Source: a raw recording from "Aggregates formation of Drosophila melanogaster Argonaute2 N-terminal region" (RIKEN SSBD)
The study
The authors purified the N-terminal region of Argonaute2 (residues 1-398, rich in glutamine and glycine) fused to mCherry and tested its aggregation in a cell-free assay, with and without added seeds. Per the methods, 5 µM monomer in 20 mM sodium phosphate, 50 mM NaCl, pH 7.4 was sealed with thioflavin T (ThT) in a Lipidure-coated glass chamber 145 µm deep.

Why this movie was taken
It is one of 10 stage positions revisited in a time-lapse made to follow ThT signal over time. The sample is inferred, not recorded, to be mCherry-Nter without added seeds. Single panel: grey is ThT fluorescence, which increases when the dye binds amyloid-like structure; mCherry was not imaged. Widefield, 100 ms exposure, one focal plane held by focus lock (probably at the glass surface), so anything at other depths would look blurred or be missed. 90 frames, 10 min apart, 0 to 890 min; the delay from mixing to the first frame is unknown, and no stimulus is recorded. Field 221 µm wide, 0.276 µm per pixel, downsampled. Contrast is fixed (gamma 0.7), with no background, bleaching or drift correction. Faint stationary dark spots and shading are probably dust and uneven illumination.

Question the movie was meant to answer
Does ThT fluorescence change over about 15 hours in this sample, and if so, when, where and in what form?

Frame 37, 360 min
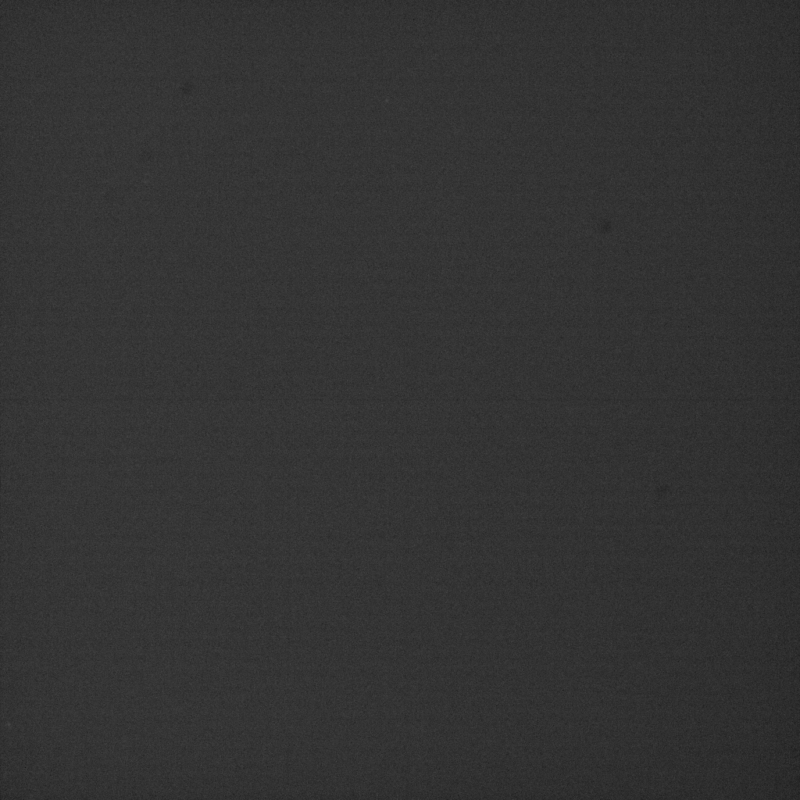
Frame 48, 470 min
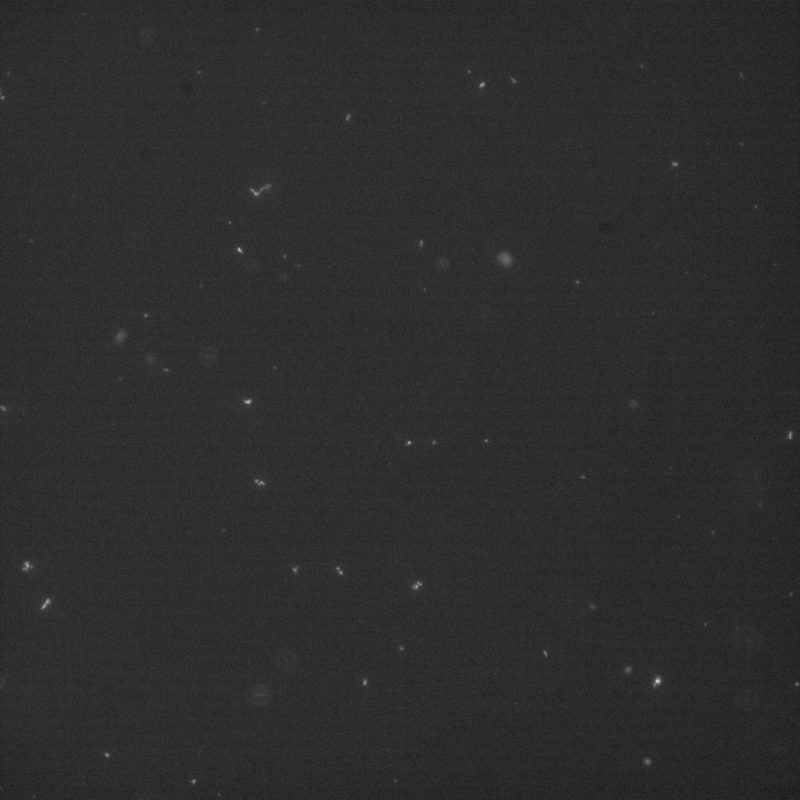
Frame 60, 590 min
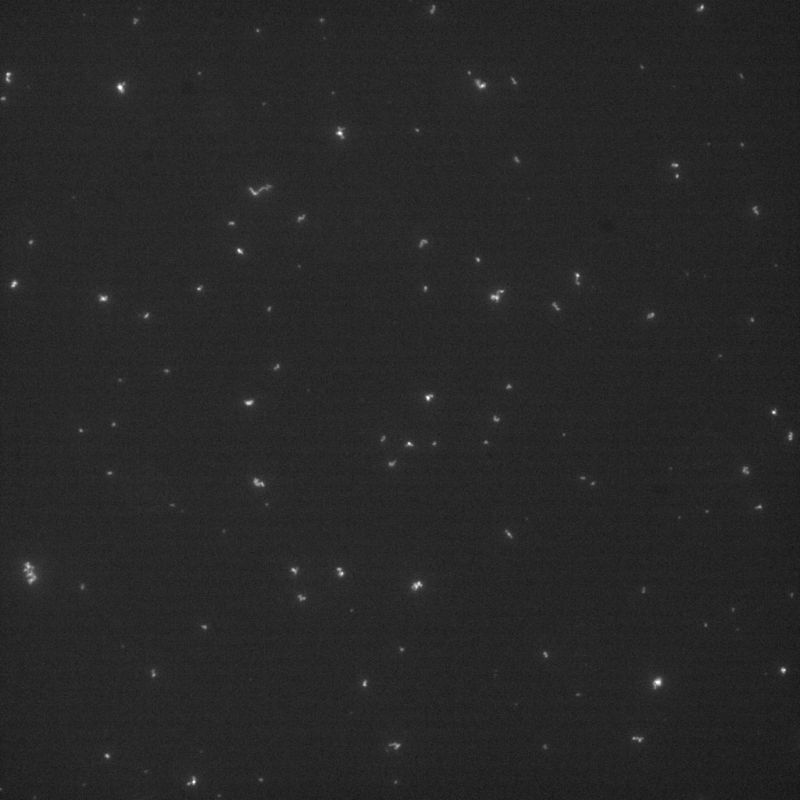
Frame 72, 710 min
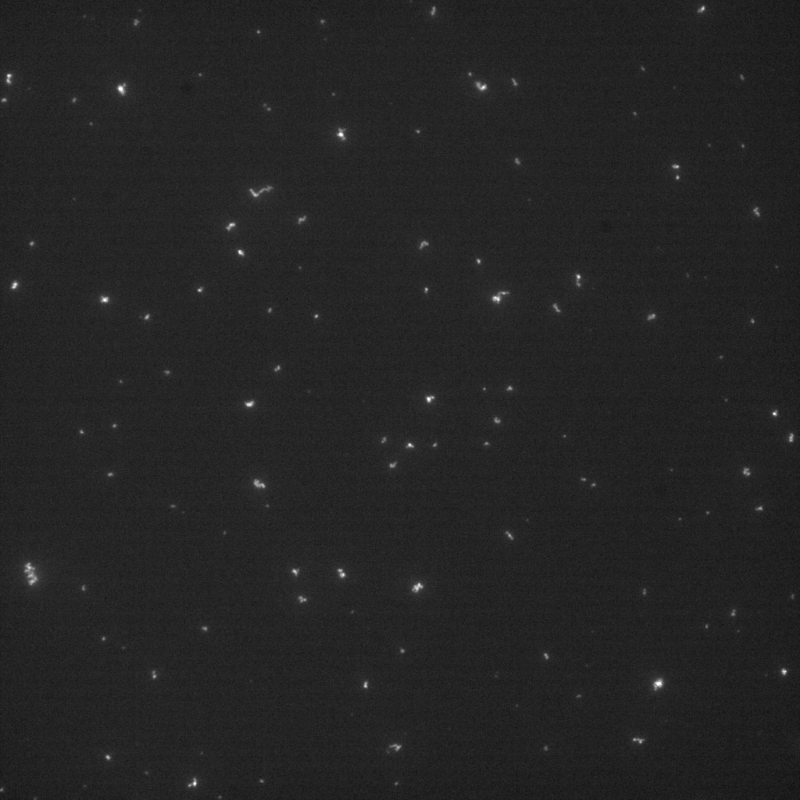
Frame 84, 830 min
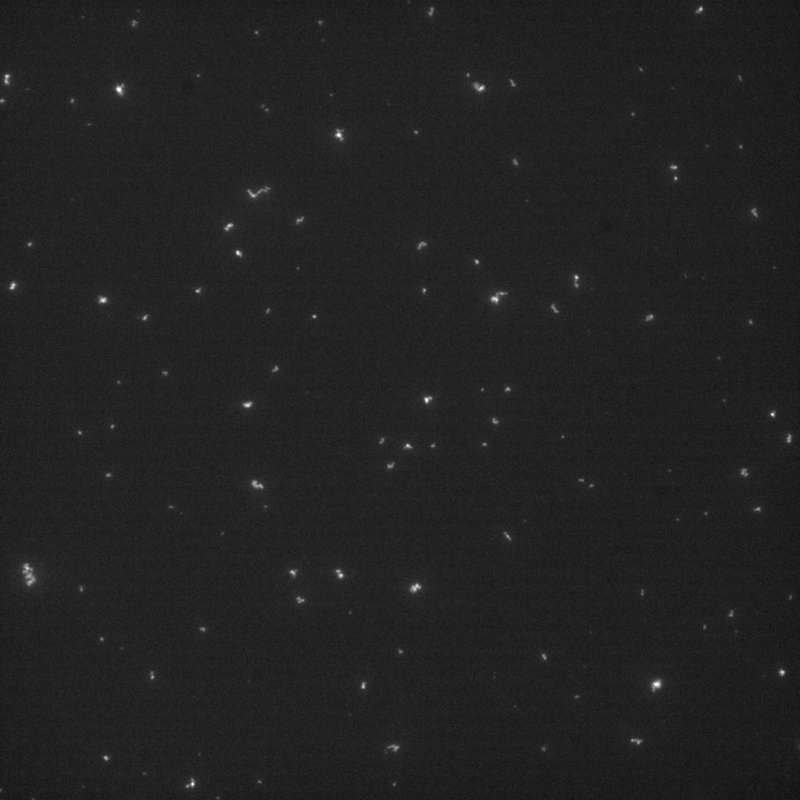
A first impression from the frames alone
Aggregates are seen in or near the focal plane 8-14 µm from a fixed assembly one frame before they join it, suggesting a mobile near-surface stage before capture. Seen: a rod lies about 9 µm from the left-edge cluster at 470 min; at 480 min it is gone and the cluster has gained a lobe. The notes record three similar cases: a kinked fragment about 14 µm from a fixed spot at 460 min and joined at 470 min; a blurred rod about 8 µm from a faint spot at 550 min and sharp on it at 560 min; and an aggregate about 9 µm from a cluster only at 660 min, with a lobe gained by 670 min. Inference: several partners were already sharp, so they were probably at or near the glass and slid, rolled or hopped along it until another aggregate immobilised them. Cluster shape would then be set by two-dimensional search on a weakly adhesive coating rather than by straight settling. The link between each partner and its new lobe is inferred across a 10 min gap.

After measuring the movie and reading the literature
Drifting protein clumps dock onto clumps already stuck
In one microscope field, 14 of 58 bright arrivals of fly Argonaute2 clumps on the glass (about 3 expected by chance) followed a loose clump of matching brightness seen nearby ten minutes earlier, and arrivals landed on clumps already stuck there five to nine times more often than their small area predicts.

The tests that would settle how these clumps move (fast imaging, a z-stack, other coatings, other fields) cannot be run here. What follows rests on one field sampled every ten minutes in one plane.

The N-terminal region of fly Argonaute2 becomes visible as ThT-positive clumps, and the question is how those clumps become lobed. The first reader noticed that a loose clump sometimes appears near a fixed one just before the fixed one grows. All four named cases are real. A rod 9 µm from the left-edge cluster at 470 min is gone at 480 min, when the cluster has a new lobe. A kinked chain 14 µm from a faint spot at 460 min sits on it at 470 min. A blurred rod at 550 min is sharp on a spot 8 µm away at 560 min. A particle at 660 min is followed by a new lobe at 670 min. In local apertures the light gained matches the visitor to within about 15%; wider apertures on the first two show more.

The test that the first reader proposed was then run over the field. Of 58 bright gains, 14 were preceded by a flux-matched visitor within 15 µm, against 2.7 at random positions, and this excess survived every brightness cut and tolerance tried. For joins alone it was 5 of 26, against 0.9 around fixed clumps that did not grow. Most gains, 44 of 58, had no matched visitor. When only sharp visitors count and the first reader's cases are left out, the excess is not significant (3 of 53, p=0.13).

Where arrivals land is more telling. Of 97 gains, 31 were on or within 1.9 µm of an existing clump, where area predicts 3.4. A conservative count that treats all 148 new spots as bare arrivals still gives a five-fold excess, and injected test spots show that detection is not better on top of clumps. Clumps that simply dropped and stuck would not do this. The likeliest reading is that clumps wander close to a poorly adhesive coating and are held by other clumps.

Two parts of the interpretation go too far. Visitors precede bare-coating landings as often as joins (9/32 against 5/27), so the mobile stage is not special to capture. Sliding or rolling is not shown: ordinary Brownian motion near a wall covers these distances in ten minutes (inference). Tiny sticky coating defects also remain possible.

The source paper (PMC10114355) already reports stepwise docking into fractal aggregates at ten-minute intervals and invokes diffusion limitation. New here are only the pre-docking position, the flux match and the landing preference: a measured detail of a known process.

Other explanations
(a) Straight settling with sticking wherever a particle lands: disfavoured by the 5- to 9-fold excess on existing objects and by the lateral displacements of the pairs. About 5% as main mechanism.
(b) Three-dimensional diffusion near the wall with repeated touches, sticking poorly to coating and well to aggregates: fits everything, not separable from a two-dimensional search, included in the best explanation. Strictly surface-bound sliding or rolling: perhaps 15%.
(c) Sticky coating defects that hold both first and later arrivals: not excluded. Gains are not enriched beyond 1.9 µm, so a defect would have to be about as small as the object. About 10-15%.
(d) Chance pairing: about 2.7 of the 14 pairs are expected by chance, so some listed pairs are probably false; unlikely for the chain, the rod and the frame-56 case, where shape or flux is retained.
(e) Local growth or brightening instead of docking: most joins are one-frame steps with changed shape (a check montage); it may explain a few weak ones and would lower the 31.
(f) Drift, focus, downsampling or display: excluded for the four cases, since neighbouring objects are unchanged and drift is 3 px or less. Frames are single exposures, not projections or averages as far as the record says. Gamma was inverted on 8-bit data, so fluxes are approximate.

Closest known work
Nearest: PMC10114355 (opened), the source paper: same protein, chamber and interval, with docking into fractal aggregates and a suggestion of diffusion-limited growth. What is left as new is only the measurement: where partners are ten minutes before docking, the flux match, and the excess of landings on fixed aggregates.
PMC6322900 (opened, passages): polyglutamine clusters in live cells collide and fuse by diffusion into branched clusters, tracked at 5 Hz. Same principle, but in cytosol and not at a coated wall.
PMC8706126 (opened, passages): Aβ1-40 adsorbs and aggregates at glass, suppressed by BSA coating; peptide adsorption, not capture of micrometre-scale aggregates.
PMC4600737 and PMC10647835 (not opened, abstracts only): near-wall Brownian motion and particle-wall interactions; general background.

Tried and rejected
Measurements against the reading or not supporting it:
- Sharp, flux-matched visitors, all gain sizes: joins 3/32 against 0.7 (p=0.047), bare 5/66 against 2.0 (p=0.053). Sharp, bright gains: joins 3/27 against 0.6 (p=0.024), bare 3/32 against 0.8 (p=0.05); all 6/59 against 1.2 (p=0.002), but without the first reader's cases 3/53 against 1.25 (p=0.13).
- Bare landings have visitors as often as joins.
- Time-shifted controls for joins reached 4/27 one frame earlier than the tested frame, against 5/27 observed, so timing alone is weak for joins.
- The >4000 cut was chosen after the weaker all-size sharp test; the any-focus result was then shown not to depend on it.
- The f47 halo as the f48 rod descending: rejected, halo flux 36-47k against 19.8k.
- Mobile visitors are not enriched near existing aggregates at 4-11 µm (37 sharp seen, 32 expected); visitors closer than about 3 µm were excluded by design.
Sharp visitors without flux matching (12/32 against 2.7) were not relied on. Transients in some late frames (61, 67, 73) are registration residuals; those beside static objects or after frame 71 were dropped. Literature searches on near-surface capture of protein aggregates found no direct match.

